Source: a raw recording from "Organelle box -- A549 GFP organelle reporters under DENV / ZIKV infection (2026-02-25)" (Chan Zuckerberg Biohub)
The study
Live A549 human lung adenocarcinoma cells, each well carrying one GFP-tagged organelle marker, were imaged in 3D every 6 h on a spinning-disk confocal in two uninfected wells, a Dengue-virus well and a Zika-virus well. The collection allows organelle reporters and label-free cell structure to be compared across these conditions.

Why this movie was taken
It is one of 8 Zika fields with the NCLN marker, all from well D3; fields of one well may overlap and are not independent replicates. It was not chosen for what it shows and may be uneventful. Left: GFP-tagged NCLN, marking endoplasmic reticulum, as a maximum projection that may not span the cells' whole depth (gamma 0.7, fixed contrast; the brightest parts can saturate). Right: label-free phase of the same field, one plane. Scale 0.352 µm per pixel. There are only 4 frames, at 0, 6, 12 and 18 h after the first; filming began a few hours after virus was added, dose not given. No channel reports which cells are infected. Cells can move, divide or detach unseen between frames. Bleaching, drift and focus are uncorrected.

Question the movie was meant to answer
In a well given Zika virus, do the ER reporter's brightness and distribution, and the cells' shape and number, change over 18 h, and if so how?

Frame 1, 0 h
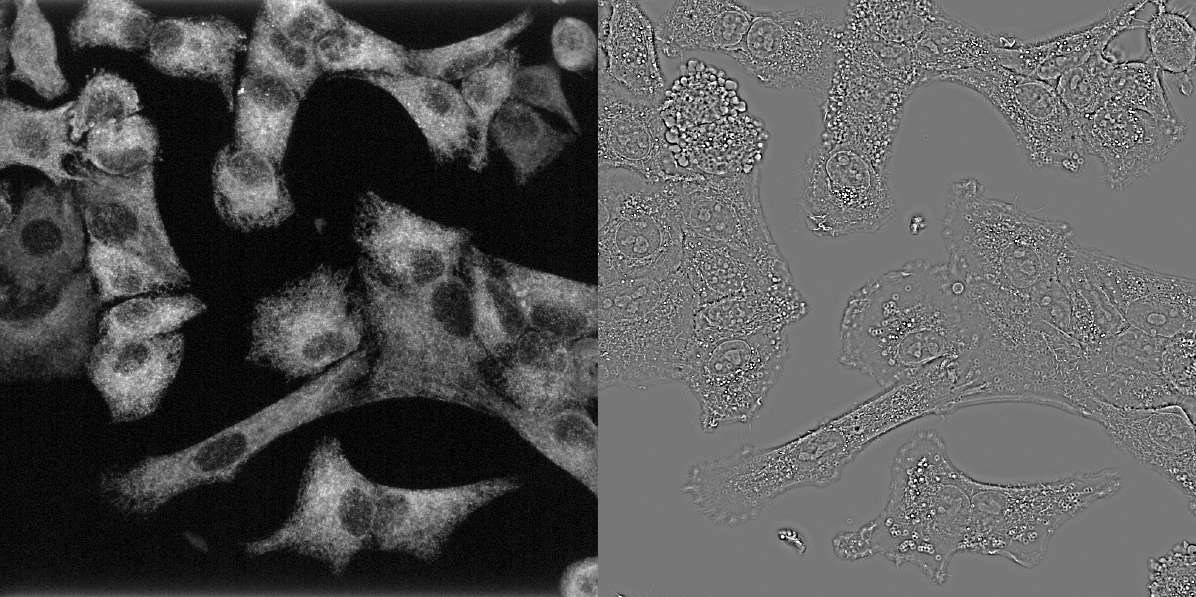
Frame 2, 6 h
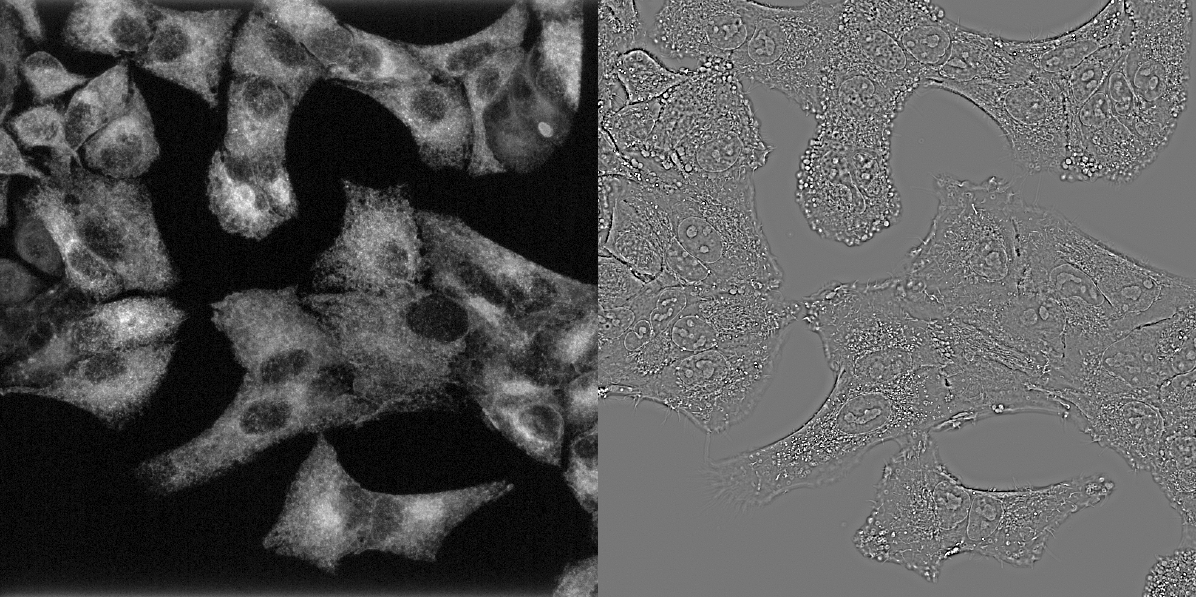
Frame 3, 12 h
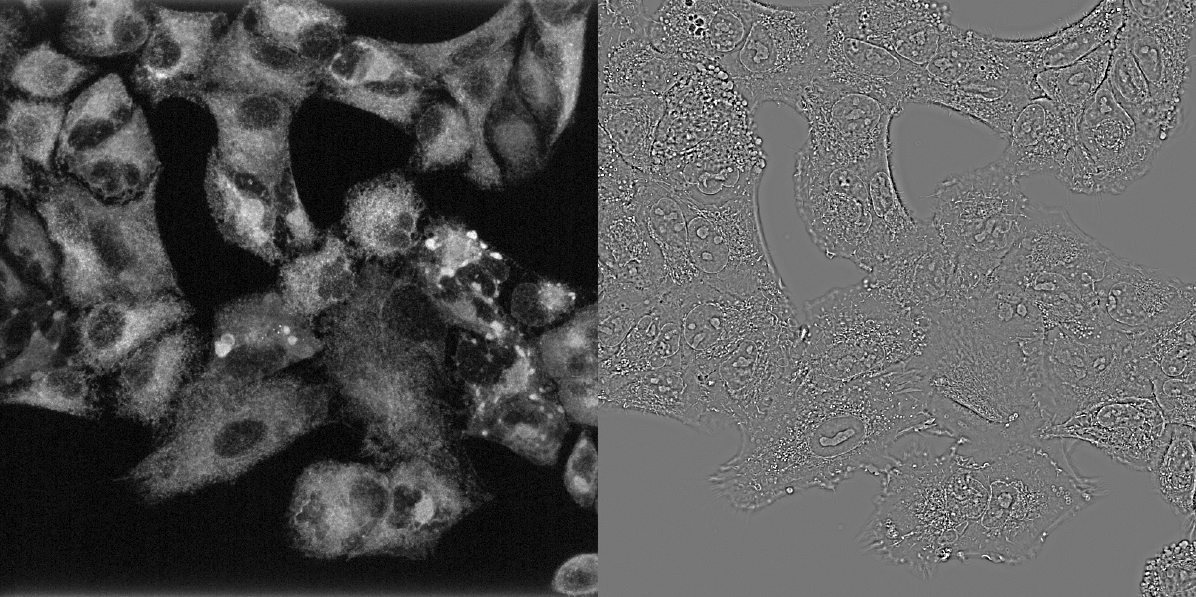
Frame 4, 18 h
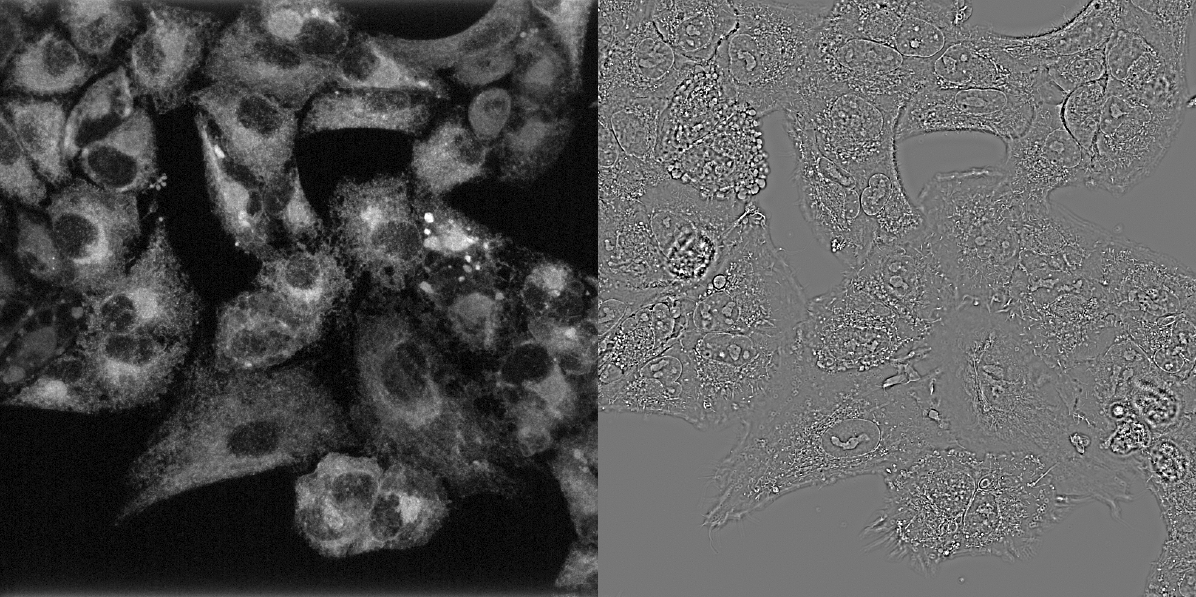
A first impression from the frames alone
Locally clustered compact NCLN bodies beside reporter-poor pockets, prominent at 12 h and fewer at 18 h. Several adjoining cells go from fine reticulum at 6 h to saturated compact bodies and dark rounded pockets at 12 h, while nearby cells keep ordinary ER. The clustering suggests a shared local cause such as local spread of infection, a clone with high reporter expression, or local stress. Zika is known to form ER-derived compartments, but bodies this large and bright could also be ER whorls, aggregated reporter or ER-phagy intermediates. Their identity is not resolved here.

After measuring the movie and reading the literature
ER clumps form in some Zika-well cells
In the well given Zika virus, an ER marker gathers into several compact bright clumps in roughly 6 of 35 cells of this field by 12 hours and in none of about 80 cells in two uninfected fields, much as published live imaging of Zika-infected cells describes; which cells were infected is not known.

What cannot be tested comes first: nothing in these movies marks infected cells, viral proteins or a second ER protein, and all Zika fields come from one well. Cause and identity are therefore inferred.

What is seen: the right-central cells have ordinary fine ER at 0 and 6 h. By 12 h about four adjoining cells carry compact bright NCLN bodies, the largest about 15 um2, with a dense mass beside the nucleus and a thinned network. A strict detector counts 1, 1, 15 and 15 bodies in the field. By eye, about 6 of 35 cells have three or more bodies at 12 h. Drift and duplicated frames do not account for this. Maximum projection could exaggerate brightness in thick places but would not readily make sharp separate bodies in flat cells.

Parts of the first reading fail. Few pixels are saturated (11 at 12 h in the region). Most of the large dark 'pockets' contain nucleoli, so they are nuclei. The drop by 18 h is slight (11 to 9) and detector-dependent. Other, separate cells also have bodies, so clustering is visual and untested.

The pattern repeats in one non-overlapping Zika field: 3 of about 32 cells at 12 h, one group going 0, 4, 16, 15 bodies, the largest reaching 29.7 um2 and the share of regional GFP rising to 18%. Another Zika field shares half its area with this one. Two uninfected fields have 0 of about 80 such cells; one dengue field has none evident. Counts are unblinded and the detector was tuned on these data.

Virus-induced ER clustering is the best explanation (about 65%). Live imaging of Zika-infected HeLa cells describes the same course, with viral proteins in the clusters (PMC10754076). Against it, the bodies are absent in the dengue field, though that paper reports dengue compartments too, and several do not converge at the nucleus by 18 h. Stress-induced ER whorls (PMC8026990) and reporter-driven stacking in high-expressing cells remain; some of the field 6 cells were bright before bodies formed, which keeps the second alive.

The record reports no result and has no paper. What is left as possibly new is narrow: the nicalin reporter marks such bodies in A549 cells. Selective enrichment is not shown. Staining for dsRNA or NS3 with a general ER marker at 12 h would decide it.

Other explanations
1. ER whorls from ER stress (15%). For: ER stress makes whorls containing Sec61 (PMC8026990). Against: nothing direct; not separable here. Missing test: electron microscopy.
2. GFP-driven stacked ER (OSER), reporter aggregates or a high-expressing clone (12%). For: a check cites GFP-tagged ER proteins causing OSER; the field 6 group includes visibly bright cells at 0 h; adjacency fits a shared lineage. Against: none at 0 h, none in multi-body form among about 80 uninfected cells, one of those fields being brighter (cell median 0.24-0.27) than either Zika field (0.14-0.18 and 0.17-0.23); the other uninfected field is similar to field 6 (0.19-0.20). Missing test: an untagged ER marker.
3. ER-phagy/lysosomal bodies or dying-cell fragments (6%). For: rounded or blebbing bright cells in Zika field 6 and dengue field 5; some detections there are such cells. Against: the main bodies lie in flat adherent cells. Missing test: LAMP1.
4. Imaging or projection artefact (2%). Maximum projection can stack ER from several depths and brighten thick regions, and gamma and fixed contrast alter apparent size; it does not easily make sharp separate bodies only in some flat cells. Checks exclude drift and duplicates.
Viral spread or lineage as the reason for adjacency: cannot tell.

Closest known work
PMC10754076 (passages opened): nearest. Same: live Zika infection, ER-membrane reporter, sparser ER plus multiple ER clusters that grow, merge and become fewer. Captions of Figs 1 and 2 and the text on Fig 3 suggest the figures show this. Differs: HeLa, RR-mNeonGreen, SIM/STED, NS-protein staining, strong perinuclear convergence.
PMC7708840 (passages opened): Zika, U87, ERmoxGFP and Sec61b; dense central tubular matrix with dsRNA. Differs: fixed super-resolution, central region.
PMC6521869 (passages opened): dengue replicon cells, EMC4 gathers in NS4B puncta, calnexin does not colocalise. No nicalin passage returned.
PMC8026990 (passages opened): Sec61-containing whorls under ER stress; not flavivirus.
PMC8041242 (passages opened): review of flavivirus compartments; no nicalin passage returned.
PMC9640912 (opened, term search returned no match; abstract): live dengue ER reporter, reports ER expansion.
PMC7505659 (not opened, abstract): nicalin is part of a multi-pass translocon.
Left as new: only that the NCLN reporter marks such bodies in A549.

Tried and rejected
Counts of bright local maxima and a looser compact-body detector were rejected as main measures: they mark cell edges and ordinary ER texture. By a check the middle threshold does not separate the wells cleanly (64, 61, 93, 74 here; up to 146 in an uninfected field). The strict detector was tuned on these same movies after looking, misses packed bodies (7 in Zika field 6 at 6 h, where more are visible) and includes a few blebbing-cell hits. Lipid droplets not supported. The phase-texture flag for adherent cells proved unreliable: it failed many bodies in flat granular cells, so it was dropped. Cell counts are by eye and unblinded. Per-cell tracking was not attempted because the 6 h gap loses identity; between-cell clustering was not tested.

